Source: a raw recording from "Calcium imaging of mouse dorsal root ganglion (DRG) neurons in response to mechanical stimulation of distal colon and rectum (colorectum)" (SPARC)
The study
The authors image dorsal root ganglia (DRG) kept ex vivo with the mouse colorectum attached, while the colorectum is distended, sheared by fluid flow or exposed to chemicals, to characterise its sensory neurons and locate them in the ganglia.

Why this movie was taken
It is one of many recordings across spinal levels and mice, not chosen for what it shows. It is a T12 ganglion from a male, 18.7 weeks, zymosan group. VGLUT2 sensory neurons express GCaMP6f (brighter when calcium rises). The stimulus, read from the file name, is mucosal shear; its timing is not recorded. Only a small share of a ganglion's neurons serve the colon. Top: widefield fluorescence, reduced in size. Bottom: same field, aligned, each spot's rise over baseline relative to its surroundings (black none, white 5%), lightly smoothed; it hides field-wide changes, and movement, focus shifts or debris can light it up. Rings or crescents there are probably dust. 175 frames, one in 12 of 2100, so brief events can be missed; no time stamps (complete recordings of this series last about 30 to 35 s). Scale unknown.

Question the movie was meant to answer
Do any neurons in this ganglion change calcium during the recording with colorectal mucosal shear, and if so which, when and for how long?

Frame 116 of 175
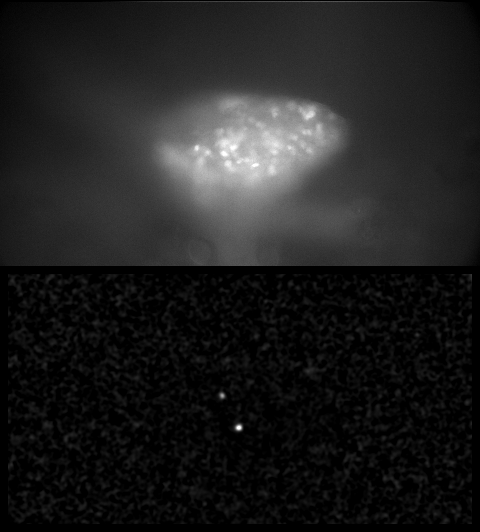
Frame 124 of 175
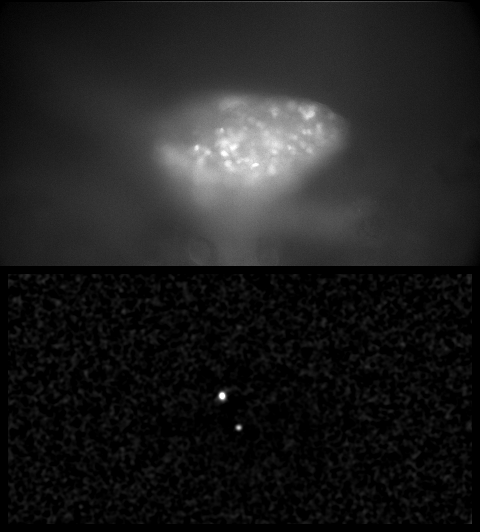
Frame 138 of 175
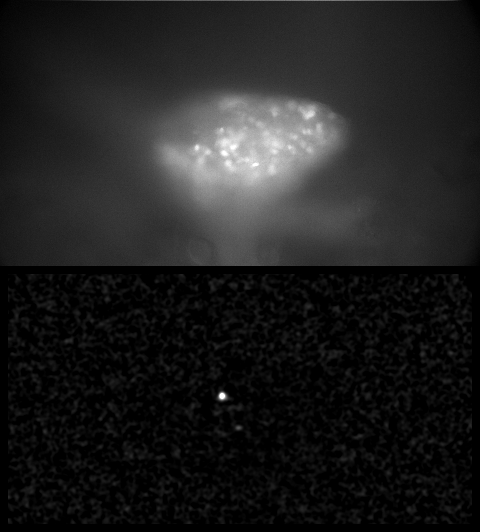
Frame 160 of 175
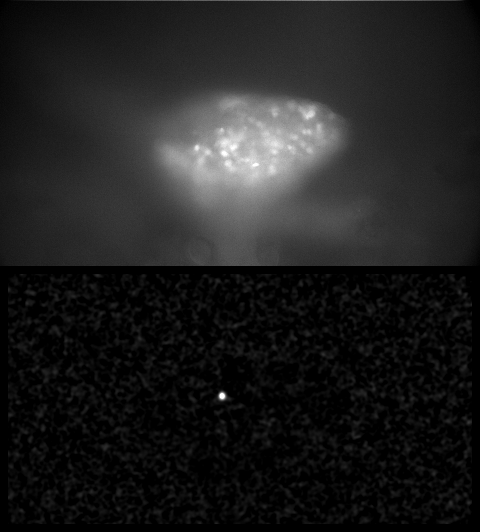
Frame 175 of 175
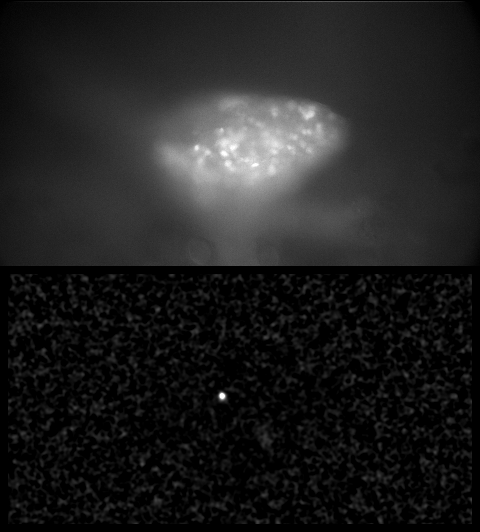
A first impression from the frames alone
A second neuron joins later and stays high to the end. Frames: a trace is visible at frame 110, a compact spot at 115-116 and a ceiling-bright spot from 120 through 175. Earlier notes report a rise from about 3.5% to 9.5% between frames 117 and 122 in the unprocessed fluorescence. Inference: a small first step followed by a larger one suggests weak firing and then a stronger burst. Activity of at least 11-13 s with no recovery in view could be a slowly adapting shear response, after-discharge in a sensitised afferent, or ongoing spontaneous firing.

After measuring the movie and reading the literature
A gut-test neuron that stays on late
In one mouse sensory ganglion filmed during a colon-flow test, a single nerve cell that was quiet for the first 108 of 175 frames brightened in steps and stayed bright to the end of the film, sagging and then brightening again, though whether the flow caused this is untested because the flow times are unknown.

What cannot be tested comes first: there are no valve times, no second shear trial of this cell, no unstimulated recording and no saline T12 shear movie. The cause of the activity is open.

The event itself is real. Two cells in this T12 ganglion change clearly. One of them, at the upper edge of the left-central cluster, is quiet through frame 108, reaches +2.4% at 109-113 and +5.4% at 114-115, eases, then climbs to +14.9% by 124-132. It is compact, unsaturated and present in the unprocessed panel; six neighbours stay within 0.8%, and none of 400 other tissue sites shows a comparable change. Alignment, averaging and display did not make it. Keeping one frame in 12 hides single spikes but cannot create a plateau of over 60 frames.

"Stays high to the end" needs refining. The display ceiling hid a sag to +11.1% at 149-154 and a second rise to +13.4% at 158-172. The sag's time constant is about 74 frames, against 9-11 in two other cells, and GCaMP6f in these somata recovers within 1-2 s. Continued firing is the simplest inference.

In the same field during probable distension this cell is flat, while a third cell responds there and is silent under shear. That fits the laboratory's mucosal class, on one run of each stimulus.

Did firing outlast the stimulus? Empty rows at the edge of the already aligned frames show ganglion movement; in the distension movie they draw a four-step staircase. Here the last shift ends at 136-137 and nothing moves until 173; three other shear movies show steps near 30 and 137-142. If so, the cell outlasted the stimulus by 33-38 frames, about 7-9 s.

Three results count against this. The first step, at 109, precedes the movement at 114. The repeated shifts are spaced like distension steps, unlike the other shear movies, so the shear label is insecure. And late activity is not unique: in 20200609 S1 one cell stayed above 4 SD in 15-18 of 19 late frames and another in 5-9. Only the high plateau, 85% or more of peak at the end, was absent from the 5 other movies.

After-discharge in a mucosal-type afferent is favoured at 45%, a chance or ongoing burst 33%. The nearest paper, PMC7991386, describes low-rate shear responses in the text read; its figures were unavailable. Ongoing activity in inflamed sensory neurons is known. This is one cell in one trial: a new case of a known kind, needing time-stamped repeats.

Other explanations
1. Ongoing or chance bursting unrelated to the stimulus: about 33%. For: onset at 109 precedes the movement at 113-114; the second rise at 154-155 has no movement beside it; cells in the 20200609 S1 shear movie also fire late. Against: silent for 108 frames here and for 175 frames in the distension run.

2. Slowly adapting response to a stimulus still on at the end: about 13%. For: valve timing not recorded. Against: displacement records suggest an end at 136-142 and the other active cell returned to baseline.

3. Calcium loading in an injured cell: about 7%. For: no recovery in view. Against: partial fall and second rise.

4. Movement, focus, debris, alignment, averaging or display scaling: about 2%. Against: same result in the unprocessed panel, compact shape, flat neighbours, three ring sizes, 0 of 400 null sites. Keeping one frame in 12 can hide single spikes and blur the onset, but cannot create a plateau of more than 60 frames.

Zymosan sensitisation is a possible cause within the leading explanation and is untested.

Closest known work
Nearest: PMC7991386 (opened): same method, same shear and distension test, includes T12 and the mucosal class. Left as new: one T12 cell with a late, persistent, two-bout signal; the text read describes low-rate resolvable spikes.

PMC6513768 (opened): lumbosacral forerunner; 29% of L6 colorectal afferents mucosal; GCaMP6f returns to baseline within 1-2 s; signals summate above 0.5 Hz, so a plateau under continued firing is expected. Differs: no T12, no persistent case in the passages read.

PMC11017743 (opened): ongoing DRG activity imaged with GCaMP6s in inflammatory pain, silenced by lidocaine. Same kind of ongoing activity. Differs: L4, paw and joint, no gut stimulus.

PMC4983623 (opened): spontaneous discharge of mouse gut afferents. Differs: nerve recording, no shear.

PMC5117853 (abstract opening only): inflammatory soup alters skin afferent activity imaged with GCaMP3. Differs: skin.

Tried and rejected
Tracking the dust ring as a marker of raw displacement failed; edge fill was used instead. Movement, focus, saturation and neighbour brightness were tested and rejected as causes. The rank test on frames 149-154 versus 158-172 treats adjacent frames as independent and used windows chosen after viewing the trace; it was replaced by the 400-site null. My first draft said no other compact cell held more than 40% of its peak; a check found one at 43-45% and clear late activity in another, so that claim was narrowed and the probabilities lowered. 20200930 L1 was too mobile for a clean count. Searches for after-discharge in colonic mucosal afferents gave no direct match.

